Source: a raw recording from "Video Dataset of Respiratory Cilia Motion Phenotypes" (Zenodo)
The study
The authors filmed mouse trachea pieces under different temperatures, drugs and ACE2 manipulations, to build a validation set for software that segments cilia and measures their motion and beat frequency.

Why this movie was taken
It is one of 14 control fields, not chosen for any event. A live tracheal ring segment from a BALB/c mouse (6-10 weeks), kept in L-15 medium and imaged within 2 days at 22 C, is seen with its ciliated edge from the side. Grey is label-free DIC in one focal plane; there is no fluorescent marker. No stimulus is recorded during the clip. The field is 64 µm wide (0.0998 µm per pixel); 125 frames, 8 ms apart, cover 0 to 0.992 s, timed from the stated 250 frames/s. Pairs of raw frames were averaged, camera stripes subtracted and the image shrunk, with fixed contrast and no registration, so very fast motion is blurred. Small motionless dark specks are probably dust in the optics, and faint lines are camera pattern. A brief slight jitter from about 0.14 s is probably rig vibration. The larynx direction and number of mice are unknown.

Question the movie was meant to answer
Is there motion along the ciliated edge of untreated trachea at 22 C, and if so where, how fast and in what pattern?

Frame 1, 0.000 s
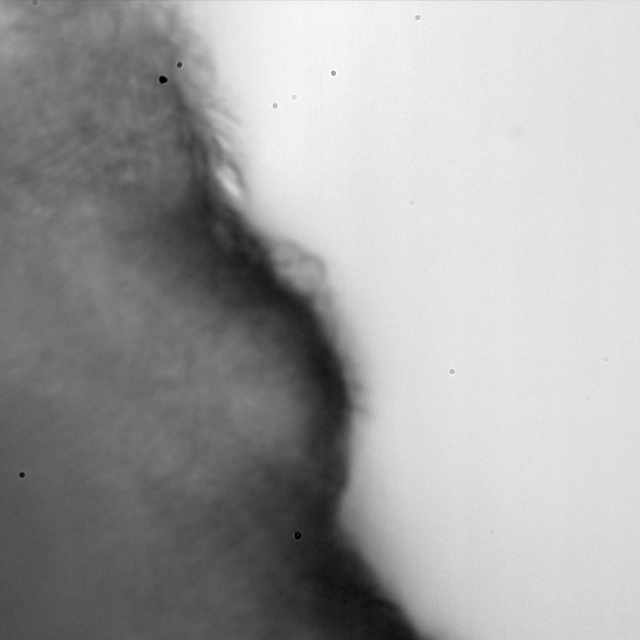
This is the lining of a mouse trachea seen edge-on, with the tissue on one side and the medium-filled lumen on the other. In mouse trachea, multiciliated cells are interspersed with secretory cells above basal cells. Each multiciliated cell carries a tuft of motile cilia, in which ATP-driven dyneins slide the axoneme's microtubule doublets to produce a bend. A stiff effective stroke and a curled recovery stroke together push fluid and mucus, normally toward the larynx. At 22 C the dyneins cycle more slowly than at body temperature, so the clip tests where this unstimulated epithelium beats, how fast, and whether neighbouring cilia are coordinated.

The epithelium still bears cilia, but unevenly. Fine filaments a few micrometres long fan out from the upper flank and lean the same way along the surface, as expected of cilia with shared polarity or caught at a similar phase. Just below them, curved strands arch over a clear gap, probably a bent tuft. Further along, a pale, rounded protrusion about 5 µm across could be a secretory cell's apical dome, a membrane bleb or a loosening cell. Short projections fringe the next bulge, while the lowest stretch shows none in this focal plane. One frame cannot show whether any of these cilia are beating.

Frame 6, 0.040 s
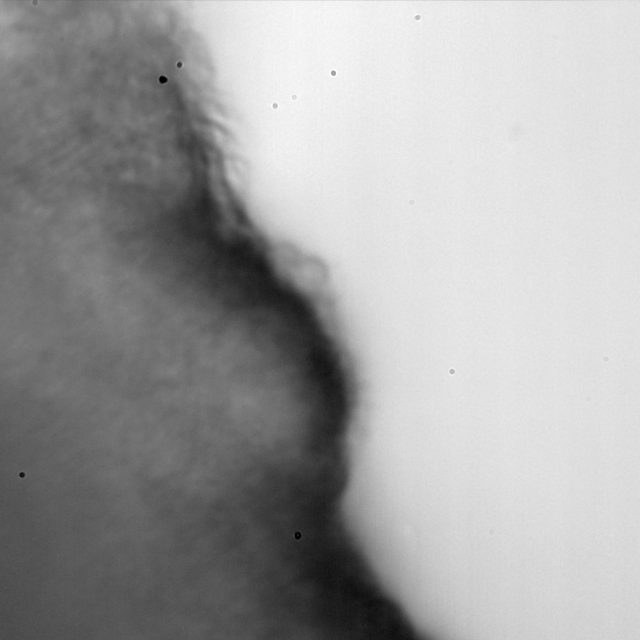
The cilia on the upper flank are actively moving: within 40 ms the arched strands give way to longer strands lying close to the surface and running toward the rounded protrusion, and the clear gap they enclosed disappears. This supports the idea of a bent tuft. The neighbouring tissue barely shifts, so vibration or drift is unlikely, and dynein-driven bending is the best explanation. The change builds over successive frames, with the filaments just above also changing angle and curvature, so adjacent tufts are moving but perhaps not in the same phase. No return is visible yet, so neither beat frequency nor stroke identity can be assigned.

The protrusion changes from a peaked to a more two-lobed, rounded outline. That is too fast for secretion or bleb growth; nearby cilia or the fluid they drive probably deform it, although bent cilia could form part of its outline. The projections on the next bulge blur and change shape, suggesting motion there too. The lowest stretch shows no sharp cilia, but the soft pale zone along its edge and in the cleft above it dims and narrows, so cilia outside the focal plane may be moving there as well.

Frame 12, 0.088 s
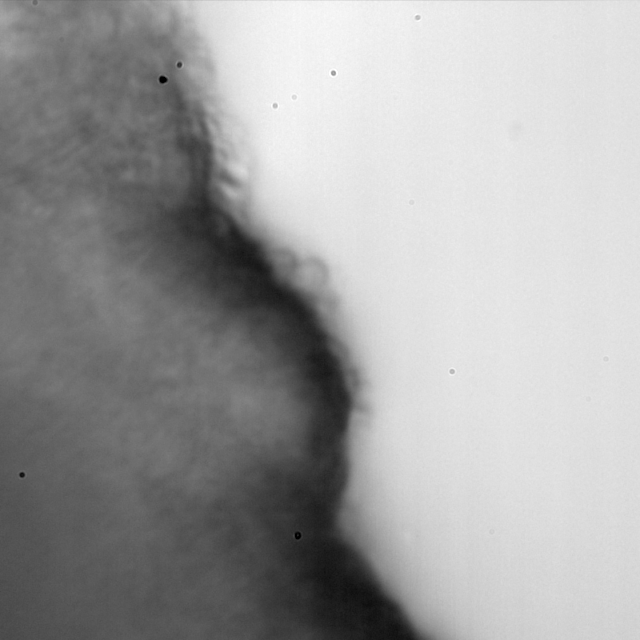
The lower tuft on the upper flank is now reversing, so its cilia are beating back and forth rather than simply being pushed over. The strands that lay along the surface toward the protrusion lift into an arch over a clear gap by about 0.06 s, then draw back into shorter, oblique bands pointing into the lumen, leaving the surface beside the protrusion bare. Dyneins on opposite sides of the axoneme probably take turns to drive this reversal. The curled path could be a recovery stroke, but averaging and overlapping cilia leave that unsettled, and one full cycle is not yet clear.

Meanwhile the cilia just above go from fanned out to lying closer to the wall. These neighbours are out of step, which could mean a phase offset, as in a metachronal wave, or simply different beat rates.

The protrusion resolves into two rounded bodies, each roughly 3 µm across, that stay attached while the cilia swing. This favours blebs or apical domes over bent cilia. Short projections sharpen on the next bulge, probably another beating tuft. On the lowest stretch the pale zone in the cleft widens again from about 0.06 s, reversing its earlier narrowing, as out-of-focus cilia swinging back would do.

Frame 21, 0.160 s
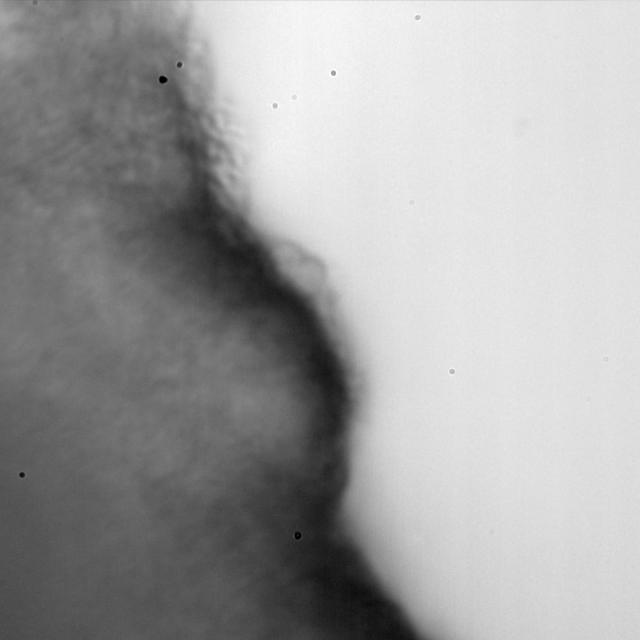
The cilia on the upper flank finish drawing in and then swing out again, so the tissue is probably well into, or starting, another beat. The broad oblique bands shrink toward the cell surface by about 0.11 s. From 0.128 s, fine, roughly parallel filaments extend into the lumen, leaning toward the protrusion, and they remain spread at 0.160 s. Low, close-to-wall shapes followed by extension suit a recovery stroke leading into an effective stroke, but overlapping cilia make this a guess.

The fan now resembles the opening arrangement. If that marks the same phase, one beat takes about 0.16 s, or roughly 6 Hz; a second repeat is needed.

The two rounded bodies stay attached but regain a peaked, joined outline under a slanting edge. Such reversible deformation fits soft blebs or domes being pushed by beating cilia, although a cilium draped across them could add that edge. The slight rig jitter cannot reshape them this way. Projections on the next bulge blur again, consistent with beating. On the lowest stretch the soft edge brightens to about 0.10-0.13 s and then darkens; most of that swing precedes or outlasts the jitter, so it too is probably ciliary motion.

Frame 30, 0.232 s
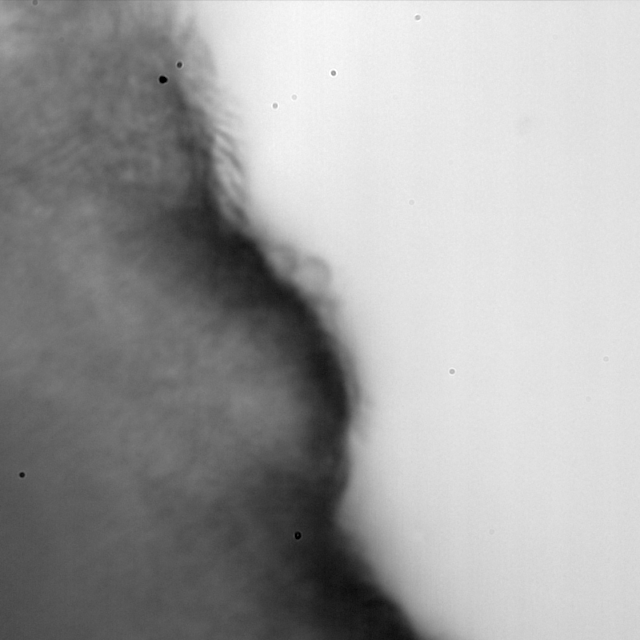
The upper-flank cilia are going through another swing, with the bend organising gradually across the tuft. The filaments shorten into a mottled layer near the cell surface by about 0.18 s, line up into broad oblique bands by about 0.21 s, then tilt into steeper, nearly parallel strands leaning toward the rounded bodies. Cilia just above fan out more clearly at the end, after the lower bands formed, so neighbours are out of step, though overlap hides any wave direction.

The tuft does not simply replay its opening: long surface-hugging strands would have been due near 0.20 s, but oblique bands stood there instead. The beat may be slower than 6 Hz or variable, so roughly 5-6 Hz is only provisional.

The inner rounded body stands highest at about 0.18 s, as it did around 0-0.03 s, then sinks and parts from the outer one from about 0.21 s. That 0.16 s return gives the bodies a rhythm of about 6 Hz, as expected of soft blebs or domes pushed by cilia or flow. Projections on the next bulge sharpen again. The soft edge of the lowest stretch starts dark and brightens again by the end, so it is moving too.

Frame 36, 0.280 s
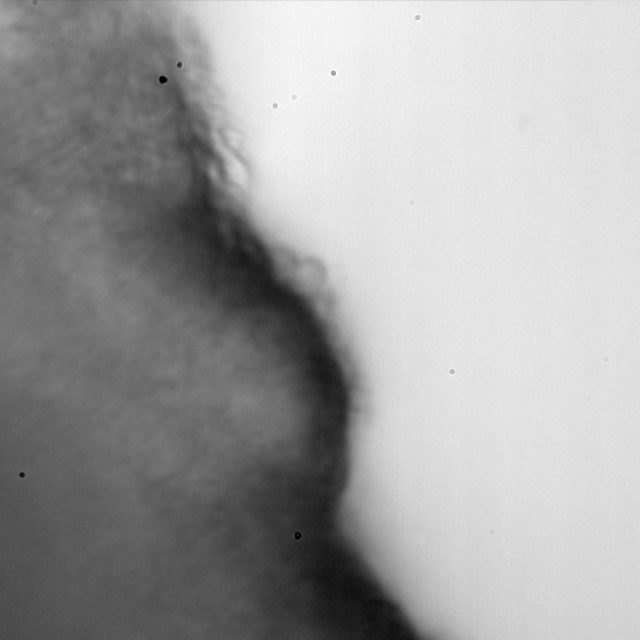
The upper-flank cilia are bending into another arched phase, and the change spreads unevenly through the tuft. The steep, near-parallel strands break up into short, crossing curves by about 0.25 s, as expected if overlapping cilia bend at slightly different times. From about 0.27 s they gather into an arch over a clear gap, while a patchy, filamentous texture appears along the surface between the tuft and the rounded bodies. Those could be cilia lying flat or a neighbouring tuft entering focus. Cilia just above, fanned out at first, become less distinct, which again suggests staggered timing.

The arch resembles those at 0 and about 0.06 s, so the opening pose may return after roughly 0.22-0.28 s, nearer 4 Hz than my earlier 5-6 Hz. Similar arches can occur in both stroke directions, so this remains provisional.

The paired bodies stay attached, but the outer one shifts slightly back and the inner one loses its clear outline, consistent with passive deformation. Projections on the next bulge change shape slightly. The lowest stretch brightens softly at about 0.25 s and fades again, roughly 0.14 s after its previous bright phase. That points to out-of-focus cilia beating near 7 Hz, faster than the flank.

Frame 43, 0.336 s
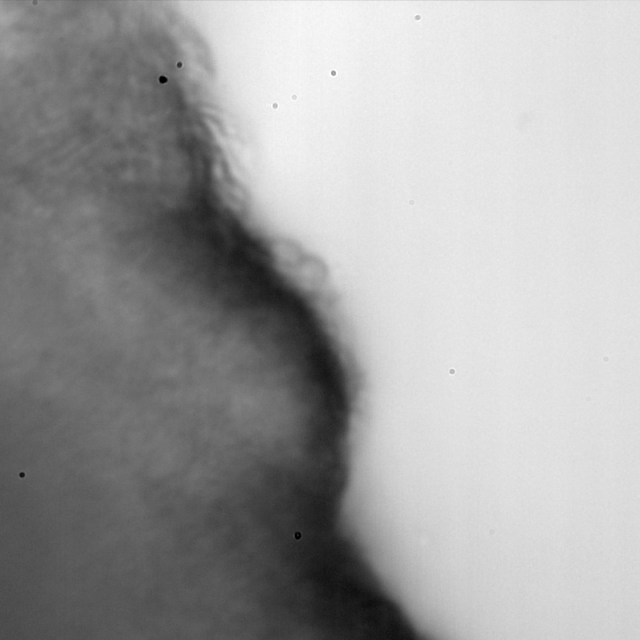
The upper-flank cilia are now repeating a sequence of shapes, not just a single pose, so this is probably a second beat cycle. The arch flattens by about 0.29 s, long strands lie along the surface toward the rounded bodies near 0.304 s, and by 0.336 s the lower tuft has drawn back into short oblique bands, leaving the surface beside the bodies nearly bare. The same order ran from 0 to 0.088 s, about 0.25-0.26 s earlier, which suggests roughly 4 Hz. Dynein slowing at 22 C could contribute to such a rate, but this clip has no warmer comparison.

Cilia just above spread into curved filaments as the lower tuft shortens, so neighbours remain out of step.

The inner body rises again to stand beside the outer one by 0.336 s, as it did near 0.02 and 0.18 s. The bodies thus keep a steady rhythm of about 0.16 s, or 6 Hz, not the quarter second of the flank cilia. They are probably soft blebs or domes driven by other, faster-beating cilia or by flow. Projections on the next bulge change shape again. The lowest stretch darkens along its edge until about 0.32 s and begins to recover, so it is still moving.

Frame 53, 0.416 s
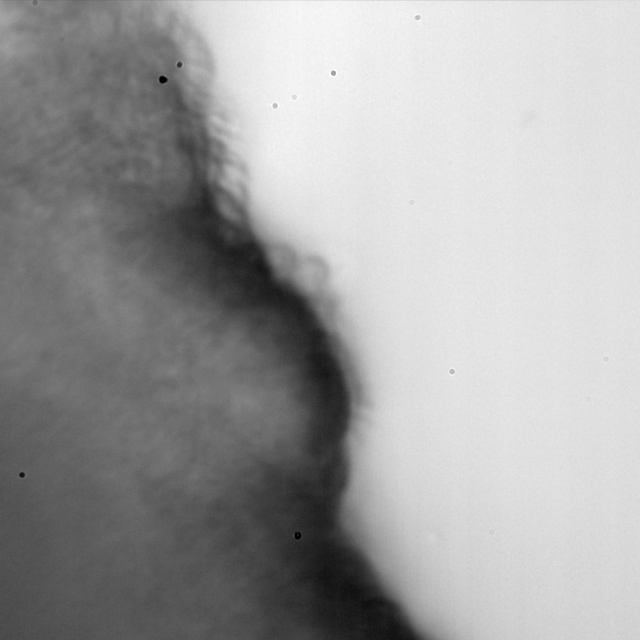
The upper-flank cilia go through the next part of their repeating beat, drawing in, reaching out and bending again within 80 ms. The lower tuft shrinks to a low, mottled layer by about 0.36 s. By 0.376 s it extends as long, slanting strands leaning toward the paired bodies, much as it did after 0.128 s, about a quarter second earlier, which supports roughly 4 Hz. The match is loose: a clear gap under curved strands then opens at 0.39-0.40 s, and by 0.416 s short, nearly parallel bands point into the lumen along much of the flank. Beat shape may vary, or overlapping cilia may cross the focal plane differently each time.

The inner body sinks from its raised position and a notch opens beside the outer one, the next half of their 0.16 s cycle. From about 0.39 s a very faint, pale, blurred patch also appears in the lumen just off the outer body. It could be mucus, shed membrane or debris near the focal plane.

Fine projections on the next bulge reach further into the lumen, again suggesting a beating tuft. The lowest stretch brightens strongly at about 0.39 s, some 0.14 s after its last bright phase, then fades, so its blurred cilia keep their own regular beat.

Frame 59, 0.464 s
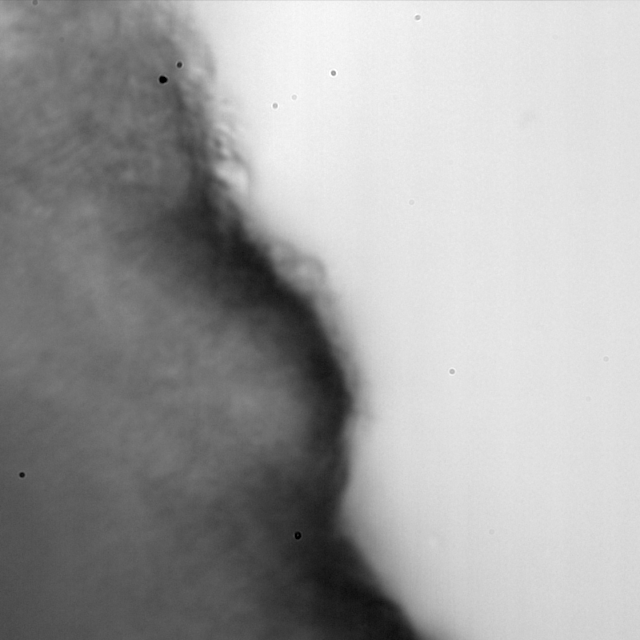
The upper-flank cilia pass from an ordered sweep into an unevenly bent phase. Short bands tilt into steeper, nearly parallel strands by about 0.432-0.440 s. From 0.448 s these converge on a bright, clear patch, and by 0.464 s they have broken into dark spots and short curves above a gap bounded by a curved outer edge. The spots may be cilia crossing the focal plane steeply, as a sideways recovery stroke would produce, but overlapping cilia could look the same.

A similar order, steep strands then crossing curves, ran from about 0.23 to 0.25 s. That spacing is nearer 0.21 s than 0.25 s, so roughly 4-5 Hz with some variability is safer than a firm 4 Hz.

The paired bodies stay distinct until about 0.440 s, then flatten; the outer one leans back toward the tuft and their outlines overlap, again fitting soft, passively deformed structures. Projections on the next bulge shorten and blur. The lowest stretch reaches a dark phase at about 0.44 s and then starts to lighten, continuing its own soft-edged beat.

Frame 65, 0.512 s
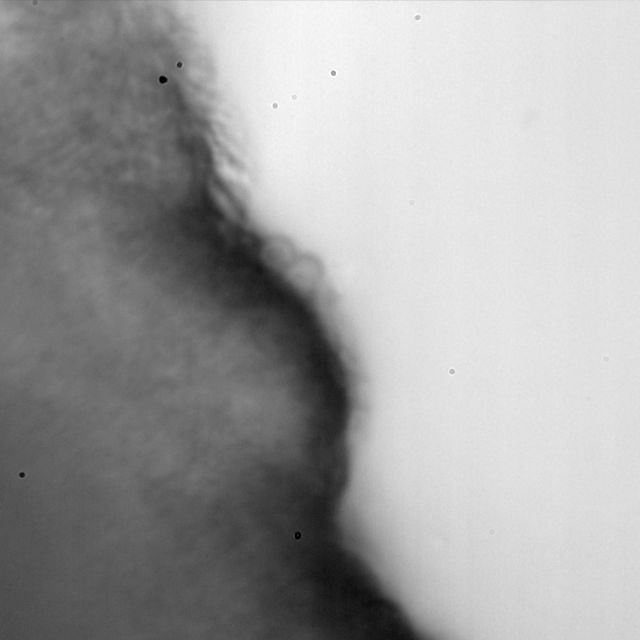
The upper-flank cilia reorganise from a tangled, bent phase into a shared orientation, so the tuft is still beating. The dark spots and clear gap break up by about 0.480 s. From 0.488-0.496 s, oblique bands form in the lower tuft, and by 0.512 s they are long, nearly parallel and lean toward the paired bodies. Finer, similarly tilted filaments line the flank above. The cilia are probably bending back into the focal plane, though stroke identity remains unclear.

The inner body rises beside the outer one again, so both show clear outlines by 0.488-0.512 s. The same raised posture came near 0.02, 0.18 and 0.34 s, about 0.16 s apart, so the bodies are nodding at roughly 6 Hz. Because that timing is steadier than any pose of the overlapping flank cilia, it is the better clock for whatever drives the bodies.

Projections on the next bulge change from a sharp tip to a softer fringe, consistent with beating. The lowest stretch brightens again at about 0.50 s, only 0.11 s after the previous time, so its blurred cilia beat at roughly 7-9 Hz.

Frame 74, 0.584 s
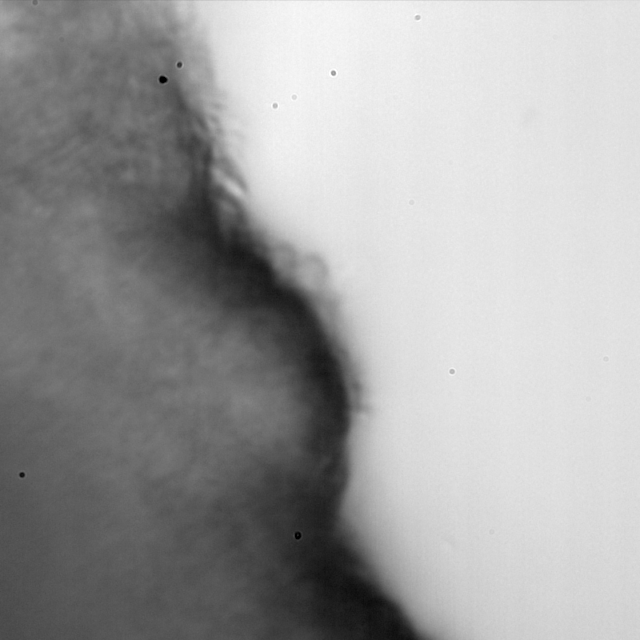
The upper-flank cilia draw in, sweep out and bend again within about 70 ms. The lower tuft's oblique bands shorten into a low, mottled layer by 0.536 s, then extend as long slanting strands by 0.560 s. By 0.584 s they curve over a bright, clear gap. Bands, collapse, extension and gap followed the same order from 0.336 to 0.40 s, about 0.18 s earlier. With the earlier 0.21-0.25 s spacings, that favours roughly 4-6 Hz with variable timing, though a faster beat with similar poses on both strokes is not excluded.

The paired bodies partly merge as the tuft collapses, then separate again from about 0.560 s as the inner one sinks. The outer body also shifts by a few tenths of a micrometre, so both may ride on a flexing apical surface as well as being pushed. The faint pale patch off the outer body persists and still lies close to it.

Projections on the next bulge sharpen into short, distinct tips, consistent with beating. The lowest stretch swings dark at about 0.545 s and then lightens, so its softer beat continues.

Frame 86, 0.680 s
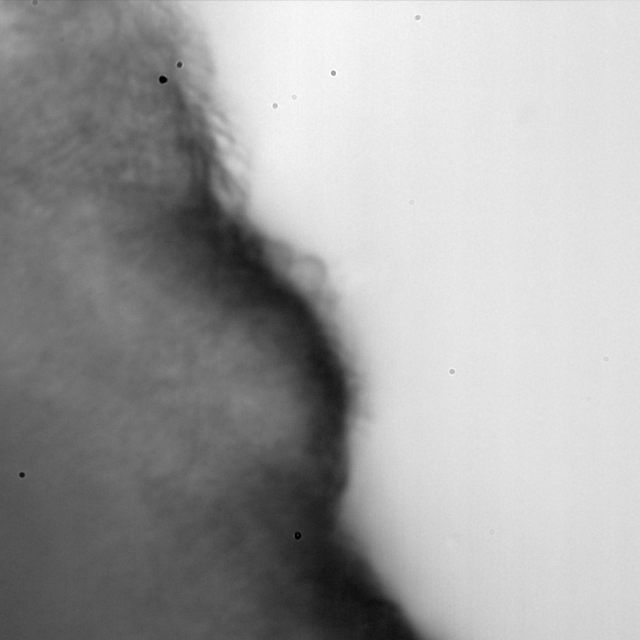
The upper-flank cilia complete another bent phase and then realign, so beating continues without obvious slowing. The arch curls around a bright gap by 0.600 s, dark spots and short curves fill it by 0.616 s, and the tuft becomes disordered at 0.632 s. Oblique bands then form by 0.648 s and lengthen into nearly parallel strands by 0.664 s. The same order ran from 0.464 to 0.512 s, about 0.15 s earlier, nearer 6-7 Hz. Combined with previous spacings, my range should widen to roughly 4-7 Hz.

By 0.680 s, the cilia higher on the flank form a row of tilted, evenly spaced filaments while the lower tuft's strands are breaking up, so these neighbours are still out of step.

The outer rounded body keeps a clear ring, but the inner one flattens into a sloping shoulder. At the matching tuft stage near 0.512 s both were rings, so their deformation is not locked to this tuft alone; unseen cilia or flow may contribute. The faint pale patch off the outer body now stretches further into the lumen, as if material were being carried off. Projections on the next bulge blur, then form a broader fringe, and the lowest stretch keeps alternating between lighter and darker phases.

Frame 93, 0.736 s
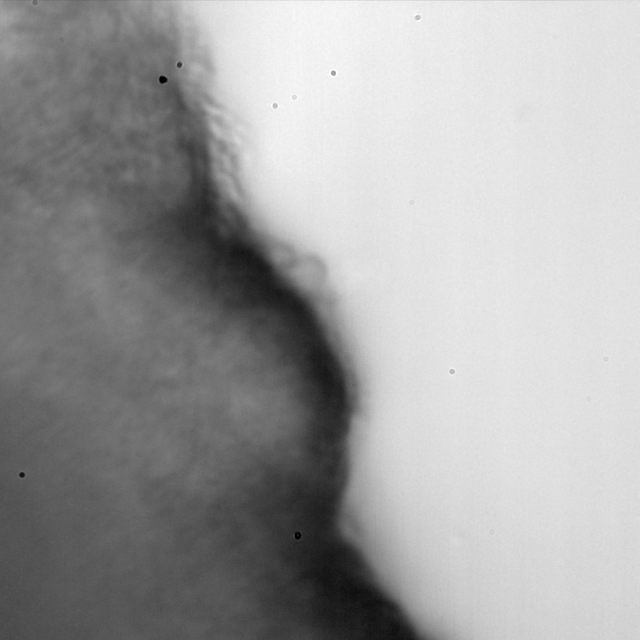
The upper-flank cilia re-form a sweep and then draw in, so the beat continues. The breaking strands become short curves around a clear patch by 0.688 s and oblique bands by 0.704 s. From 0.720 s the lower tuft's bands fragment into a mottled texture, which by 0.736 s is a low layer near the cell surface, while filaments just above still reach into the lumen. Neighbouring cilia are therefore still out of step.

Similar low, mottled layers appeared near 0.18, 0.36 and 0.536 s. That roughly 0.18-0.20 s spacing favours about 5-6 Hz for the lower tuft within my 4-7 Hz range, although the disorder at 0.632 s did not fit this series and overlap could mimic the pose.

The inner rounded body regains its outline beside the steadier outer ring, so its flattening was reversible, as expected of a soft bleb or dome. The faint streak off the outer body keeps lengthening into the lumen. Projections on the next bulge shorten. A pale fringe shows clearly in the cleft below the bulge at 0.736 s. It is a sharper glimpse of the soft, repeated light-dark swings seen along this stretch since the start, so cilia probably beat there just outside best focus.

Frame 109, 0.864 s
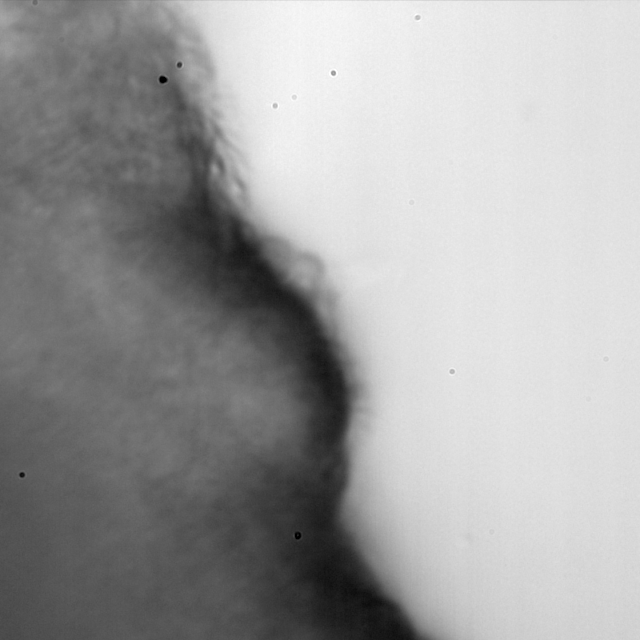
The upper-flank cilia repeatedly bend and realign, with no sign of stopping. From the low, mottled layer, curved strands arch beside a clear patch by 0.760 s and become oblique bands by 0.800 s. The lower tuft is low and mottled again by 0.824 s, then opens into bright gaps and dark spots by 0.864 s, while cilia just above form fine strands tilted along the surface, so neighbours still differ in timing.

The two low layers are only about 0.09 s apart, half the spacing I used for 5-6 Hz, and oblique bands recur 0.10 s after those at 0.704 s. Across the clip so far, the tuft end nearest the bodies does return to similar shapes every 0.09 s, but it matches itself better every 0.18 s. Both strokes therefore probably pass through these poses, giving about 5-6 Hz, though an 11 Hz layer overlapping it is possible.

The paired bodies merge by 0.776 s, separate by 0.800 s, and at 0.864 s the outer one is narrower beside a smooth inner dome, again deforming reversibly. Projections on the next bulge lengthen. The lowest stretch darkens at about 0.75 s, brightens strongly at 0.80 s and darkens again by 0.864 s, so its beat is now well supported.

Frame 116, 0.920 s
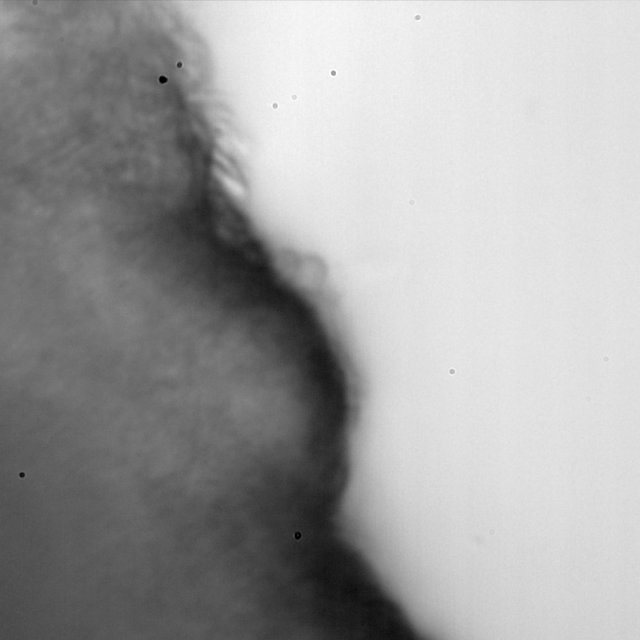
The upper-flank cilia turn from a crossing, strongly bent arrangement into an aligned one, so beating is still vigorous near the end of the clip. Bright gaps and dark spots merge into a looped outline by 0.880 s, break into crossing curves at 0.896 s, then sharpen into oblique bands leaning toward the paired bodies by 0.912-0.920 s. Spots gave way to bands over a similar 0.03-0.05 s after 0.464 and 0.616 s, suggesting a reproducible part of the stroke. Cilia just above meanwhile lift from along the surface into a fan, so bending is staggered along the flank.

Oblique bands have now formed about nine times since 0.088 s, averaging roughly 0.10 s apart. Since the tuft as a whole repeats best after about 0.18 s, these bands more probably form on both strokes of a 5-6 Hz beat than once per beat at 10 Hz.

The inner body rounds up again beside the outer ring, showing reversible deformation, and the faint streak off the outer body reaches further into the lumen. Projections on the next bulge soften. The lowest stretch lightens only weakly near 0.91 s, so its beat varies in strength from cycle to cycle.

